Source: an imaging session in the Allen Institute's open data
# A motor cortex cell changes its response around water while slow drift wins the task

For nineteen minutes, one cell near the surface of a mouse's motor cortex dimmed slightly when water arrived. Then the rhythm of the task changed, and so did the cell. It began to fall well before the water and to surge just after it, and the surge was still there when the session ended 23 minutes later.

This cell had no control over the reward. A different cell did, and that one delivered 198 successes in 198 trials while the task was made ten times harder. The perfect score looks like learning, but it rested on a slow brightening seen in every recorded cell. The light from this patch of cortex therefore changed on two time scales: responses of a few seconds, one of which reversed midway through the task, and larger movements of each cell's baseline over minutes.

## The circuit and the experiment

The upper layers of motor cortex combine input from the senses, the thalamus and other cortical areas, and pass the result to the deeper cells that command movement. Excitatory pyramidal cells there are interwoven with several kinds of inhibitory cell. The circuit also receives news of reward, which is thought to help decide which activity patterns are strengthened.

A brain-computer interface tests this by making reward depend on one chosen neuron, the conditioned cell. In published work with this task, mice raised that cell's activity within tens of trials, most other cells changed little, and brief bursts did the work (Daie and colleagues, 2026, bioRxiv preprint).

Here, 27 hand-picked cells were imaged 58 times a second, 120 µm deep in primary motor cortex, near the top of layer 2/3. The mouse was a six-month-old female, two days into water restriction and so probably new to the task. She carried the gene-editing enzyme Cas9, but the records name no edited gene, labelled cell type or indicator. I treat the cells as neurons and their brightness, which includes some light from surrounding fibres, as a calcium signal. She sat head-fixed in a tube, so running could not be studied.

Three minutes of rest preceded 42 minutes of task. After a cue, a spout travelled 7 mm towards the mouth, at a speed set by how far the conditioned cell's brightness exceeded a fixed floor. If it arrived within 10 seconds, a lick released water, and she collected all but one of the 198 drops on offer. The spout then stayed for at least three seconds, and withdrew once the cell's signal was briefly low. The experimenter cut the gain, the speed bought by a given brightness, five times. The last cut came at trial 71.

Task responses below are percentages of a cell's own brightness over the surrounding minute, with sideways brain movement discounted.

## One cell changes its relation to water

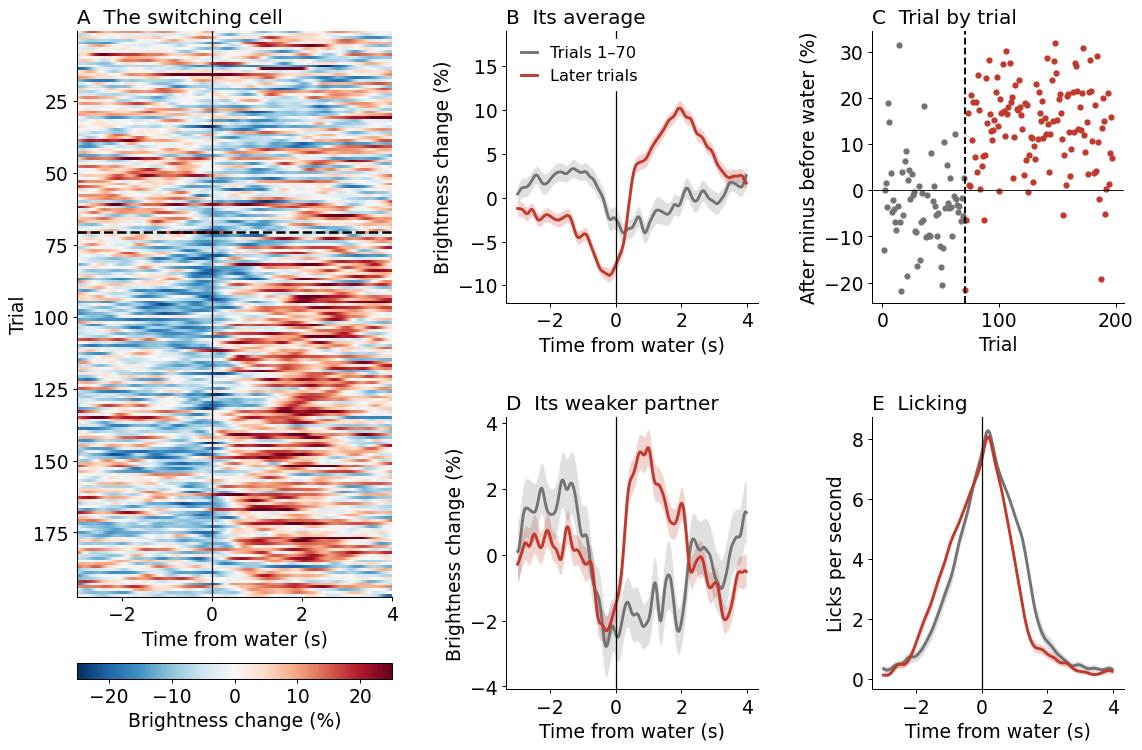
*Two cells before and after the last cut in gain (dashed line). Grey marks the first 70 trials and red the later ones. Shading is the standard error.*

Over the first 70 trials, the switching cell was on average 2.7% dimmer after water than before it, comparing 0.5–2 seconds afterwards with the preceding second. Over the next 127 rewards it was 13.7% brighter, about half of which was recovery from a dip. It rose on 29% of the early trials and 93% of the later ones. The best dividing point in its record falls at trial 73, two trials after the last cut, and shuffled blocks of trials almost never gave so sharp a division (p < 0.001).

The new pattern arrived in two stages. The dip before water came at once, reaching 6.5% below baseline in the first ten trials, though it largely vanished in the session's last dozen. The surge after water took about thirty trials, or five minutes. It stood at 0.3%, 1.9% and 4.6% above baseline in successive sets of ten, and at 8% thereafter. The mature surge was half complete 0.5 seconds after water and peaked near two seconds.

A second cell made a smaller version of the change at the same trial, from −0.4% to +3.5%. The pair also fluctuated together around their average responses (correlation 0.32), which may reflect common input. The other 25 cells largely kept their pattern across the change (correlation 0.89), although four of them shifted by about 3% in the opposite direction.

The cut had altered the mouse's situation in an unexpected way. A lower gain slowed the spout, but it also made the low signal needed to end a trial easier to reach. The median wait after water fell from 8.2 to 3.9 seconds, and rewards became more frequent, rising from 3.7 to 5.5 a minute. An irregular task became a steady rhythm, with the same valve opening for every drop.

Simple timing does not explain the switch. Sixteen early trials with equally slow approaches gave no surge (−5.7%), while 22 late trials followed by long waits still gave one (+9.2%). Fifteen late bouts of licking without water gave none, but they were too brief to show that water itself was needed. The reversal was also plain before any allowance for brain movement.

The mouse's body did change, however. Her licking began about half a second earlier, its length after water shortened from 1.5 to 1.2 seconds, and the tiny displacement of her brain around each reward took a new shape at trial 71. She may have adopted a new posture or drinking routine. The cell could be reporting that faithfully, with no change in its own synapses. Part of its dip may even be mechanical, because the brain shifted in depth just before water. By the time of the surge, that shift was over.

Other work offers a candidate identity. Inhibitory cells that make the peptide VIP are activated by reward throughout cortex, and they release pyramidal cells from other inhibition (Szadai and colleagues, 2022, eLife). In motor cortex their reward responses become more reliable over a week of conditioning, whereas those of pyramidal cells habituate (Lee and colleagues, 2022, eLife). My guess is that the switching cell is such an interneuron, recruited by a change in behavioural state. Nothing here identifies its type. The session shows only that a reward-timed response can appear within minutes, long after the water itself has ceased to be new.

## Four cells rise with the approach, and three fall as the brain shifts

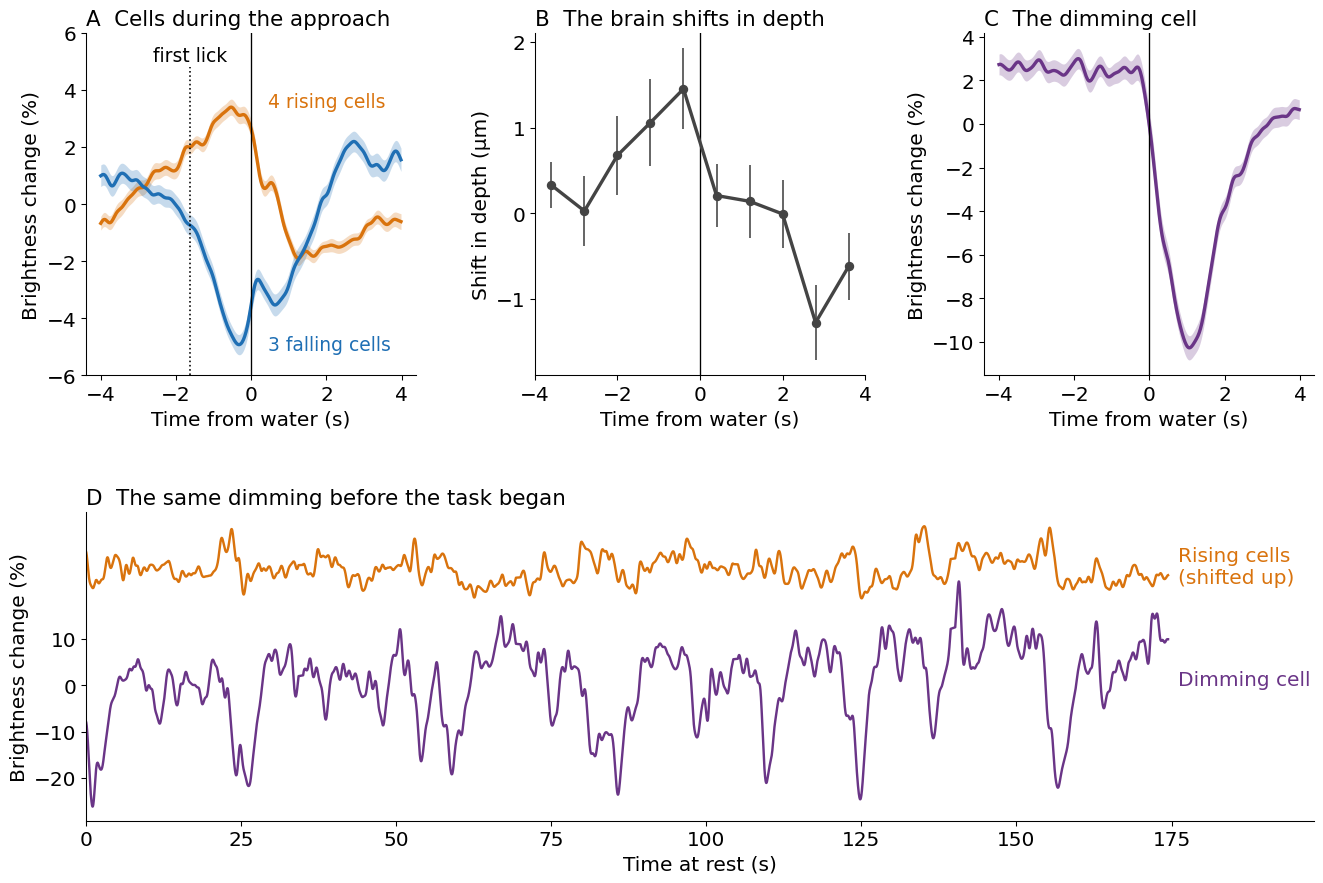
*A to C: averages over the 127 rewards after the last cut, with standard errors. D: the rest period, before the task.*

In the later trials, four cells climbed as the spout drew near. In the final second they were 2.9–6.9% brighter than at the start of the trial, and they dropped back within about a second of the water. The conditioned cell was one of them. Three other cells, besides the switching cell, fell by 4.0–5.2% and recovered as drinking ended. These patterns were dependable: odd and even trials gave almost the same result across cells (correlation 0.97).

Both groups kept time with the start of licking. The mouse first touched the spout a median of 1.6 seconds before the reward, when it still had 2.4 mm to go. When that first lick came early, 2.2 seconds before water, the rising cells were halfway up at 2.9 seconds before water. When it came late, at 1.1 seconds, they were halfway up at 1.6 seconds. They thus led the tongue's first contact by half a second or more, although she may already have been licking the air. The falling cells followed, reaching their halfway point just after contact.

Movement-related activity is known to be widespread in the mouse brain and strongest in motor regions (Wang and colleagues, 2025, Nature Neuroscience). The rising cells probably receive input related to preparing or starting to lick, although touch from the approaching spout would fit too.

Responses this small sit close to mechanical effects. The brain slid about 1 µm sideways during the approach, and a micrometre changed a typical cell's brightness by 2%. At least three further cells seemed to rise for this reason alone, and one of the three falling cells emerged only once the slide was discounted.

The brain also shifted about 2 µm in depth (panel B), and the falling cells may simply have slipped out of focus. Of all 27 cells, these three dimmed most with such shifts even when the mouse was not licking, by up to 2–3% per micrometre. That would be enough to produce their whole fall. The rising cells barely followed depth at those times. Yet a slow 6 µm drift the other way, near the end of the session, did not brighten the falling cells, so they could instead be steadily active neurons that are inhibited whenever she moves. The two groups were also opposed at rest (correlation −0.28), but both then tracked brain movement, so this need not mean that one inhibits the other.

## The cue leaves little trace, and most cells respond weakly

Only ten of the 27 cells had reliable approach or reward responses larger than 2%. Between six and eleven, depending on the moment taken as baseline, had none that could be told from chance. The rest had reliable but small ones, which could come from surrounding fibres or leftover movement.

Some of that indifference belonged to clearly active cells. One weakly responding cell produced the sharpest events in the recording, 50 flashes averaging 25% in height and a third of a second in width. Whatever drove them was not reliably tied to approach or reward. Only two other cells, including the conditioned one, produced such flashes often. Single frames were noisy, so weak firing elsewhere would have been missed.

No cell changed by more than about 2% in the half second after the cue, early or late in the session. Cue responses are common in the published version of the task. Here the cue carried little news, since the spout began to withdraw three quarters of a second before it. That withdrawal raised one of the rising cells by about 3% in the first 70 trials and by an uncertain 1–2% later. The lack of cue responses may also reflect an inexperienced mouse, or simply this small sample.

## The steadiest reward response may be a shadow

One cell dimmed after 181 of the 197 rewards, by 10% on average. In later trials it began to dim just before the water, reached its lowest point 1.1 seconds after it and had recovered halfway by two seconds (panel C above). Sideways movement barely affected it. It could easily be taken for a neuron inhibited by reward.

Yet it needed no reward. During the three minutes of rest it dimmed eight times, by 15–26% (panel D). Those dips tended to come about two seconds after activity in the rising cells (correlation −0.39), and equally after shifts of the brain, so they probably followed fidgets. In the task, a larger than usual rise in those cells was weakly linked to a deeper than usual dip 1.3 seconds later. The dip also took about the same fraction of the cell's light whether its baseline was high or low, and most other cells dimmed faintly along with it.

Those features suit a blood vessel. Active cortex dilates nearby arterioles after a delay, and the extra blood absorbs light. Such shadows alter even fluorescent proteins that cannot sense activity, sometimes by as much as calcium signals do (Yogesh and colleagues, 2025, eLife). I favour a vessel above this cell. Slow inhibition remains possible, since the dips were brisk and no vessel was measured. The dimming also began 0.6 seconds earlier after trial 70, another sign that the change at that point reached beyond the switching cell.

## Every cell grows brighter

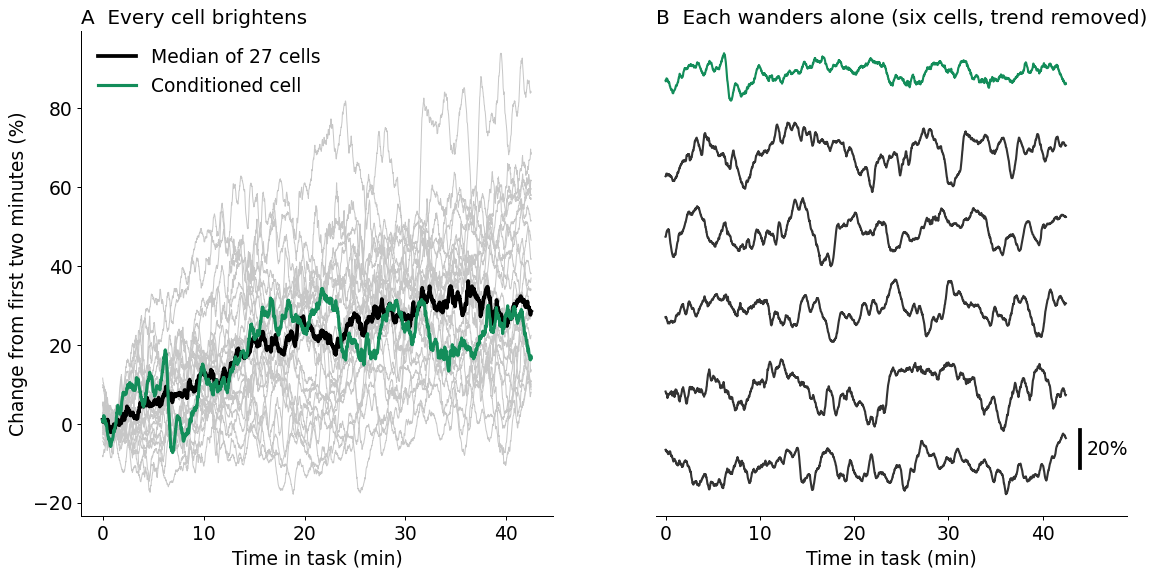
*A: slow brightness of all 27 cells. B: the conditioned cell (green) and five cells with pronounced wandering.*

Between the first and last two minutes of the task, all 27 cells brightened. The median gain was 33%, and the range was 6–84%. That is several times the size of a typical task response, and in the opposite direction to bleaching. The conditioned cell gained 25%, ranking sixteenth. Cells with no task response brightened about as much as the others.

The rise was a real increase in collected light. Frame-to-frame noise grew as it should when more photons arrive, which would not hold if the detector had merely amplified more. Nor did it need a drift in focus. At about 34 minutes, when the estimated depth was within a micrometre of its starting value, the cells were already 34% brighter.

The cause is unknown. Sustained arousal could raise steady firing or resting calcium across the circuit. Prolonged illumination could alter the indicator or stress the cells, and the light path could have slowly improved. With no signal from a calcium-insensitive marker during the task, these cannot be separated. The rise should not be read as a 33% increase in firing.

## Each cell also wanders on its own

On top of the common rise, each cell moved between brighter and dimmer spells. The typical standard deviation of this wandering was 5%, and a cell's level took about 90 seconds to lose most of its resemblance to what it had been. Nineteen cells changed by more than 15% within one minute at least once, relative to the rest of the field.

The cells did this almost independently. The average correlation between pairs was 0.05. The strongest shared pattern accounted for 16% of the wandering, against 14% expected by chance. Brain position explained 13% against a chance level of 11%, and licking and reward explained 4% against 3%. Arousal, laser power or a moving focal plane should each have moved many cells together.

The wandering did not need the task either. Over stretches of equal length, cells covered a range of a little over 10% both at rest and while the mouse worked. In the conditioned cell it had direct consequences. In the seventh minute that cell lost 21% of its brightness in about half a minute, while the median of the others did not move. With the gain unchanged, the spout's journey lengthened from about one second to nearly five.

A process private to each cell is the simplest explanation. It might be a slowly varying rate of steady firing, or the cell's own handling of resting calcium. Cells overloaded with indicator might also behave this way, and the scarcity of sharp flashes keeps that possibility open. Whether healthy motor cortex generally wanders this much cannot be decided from one field.

## The baseline earned the water

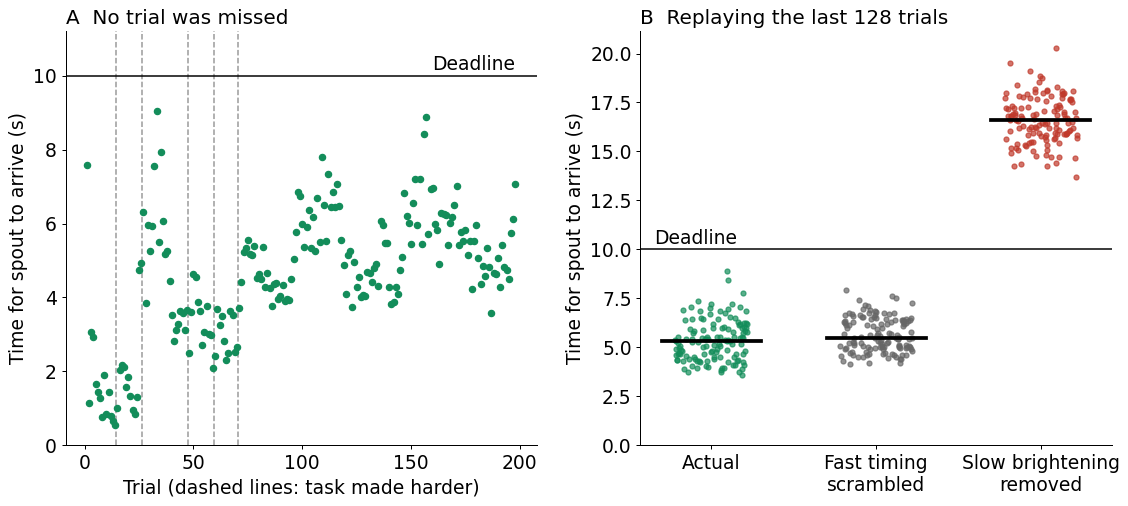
*A: every completed trial. B: actual arrival times at the final gain, and the times that altered versions of the conditioned cell's signal would have produced. Bars are medians.*

The floor above which the conditioned cell drove the spout never changed. At rest the cell exceeded it 43% of the time. At the opening gain, that resting signal alone would have won every trial in about three seconds, mostly because noise kept crossing the floor. In the last 128 trials and the intervals between them, the cell was above the floor 93% of the time. The spout therefore crept forward almost continuously and arrived in a median of 5.3 seconds. The cell's brightness between trials, when it could not advance the spout, predicted how long nearby trials took (rank correlation −0.81).

Replaying the cell's signal through the task's rule, at the final gain, shows which part mattered. With its moment-to-moment timing scrambled and its slow level kept, all 128 trials still succeeded, in a median of 5.5 seconds. With its timing kept and its baseline held at the starting level, none succeeded, and the median journey would have lasted about 17 seconds. The brightening had in effect offset the experimenter's cuts. Thirteen of the other 26 cells would have won at least nine trials in ten had they been put in control.

The conditioned cell did contribute something. Its 3.9% rise before water was well above the rise of under 1% expected merely because its own signal ended the trial. Its timing saved about 0.3 seconds per trial compared with randomly placed starts. Evidence that this was learned is weak. The rise was smaller, 1.6%, in trials 25–70, but those trials were mostly short. In early trials of matching length it was already 4.3%, and it did not grow over the last 127 rewards. Other cells that controlled nothing rose alongside it.

My guess is that the circuit had no error to correct. No trial failed, and better timing bought little, so there was scant pressure to single out one neuron as the circuit does in published sessions. In this one mouse, the clearest change in a fast response appeared in a cell that earned nothing, and it began when the rhythm of the task and the animal's own routine changed.

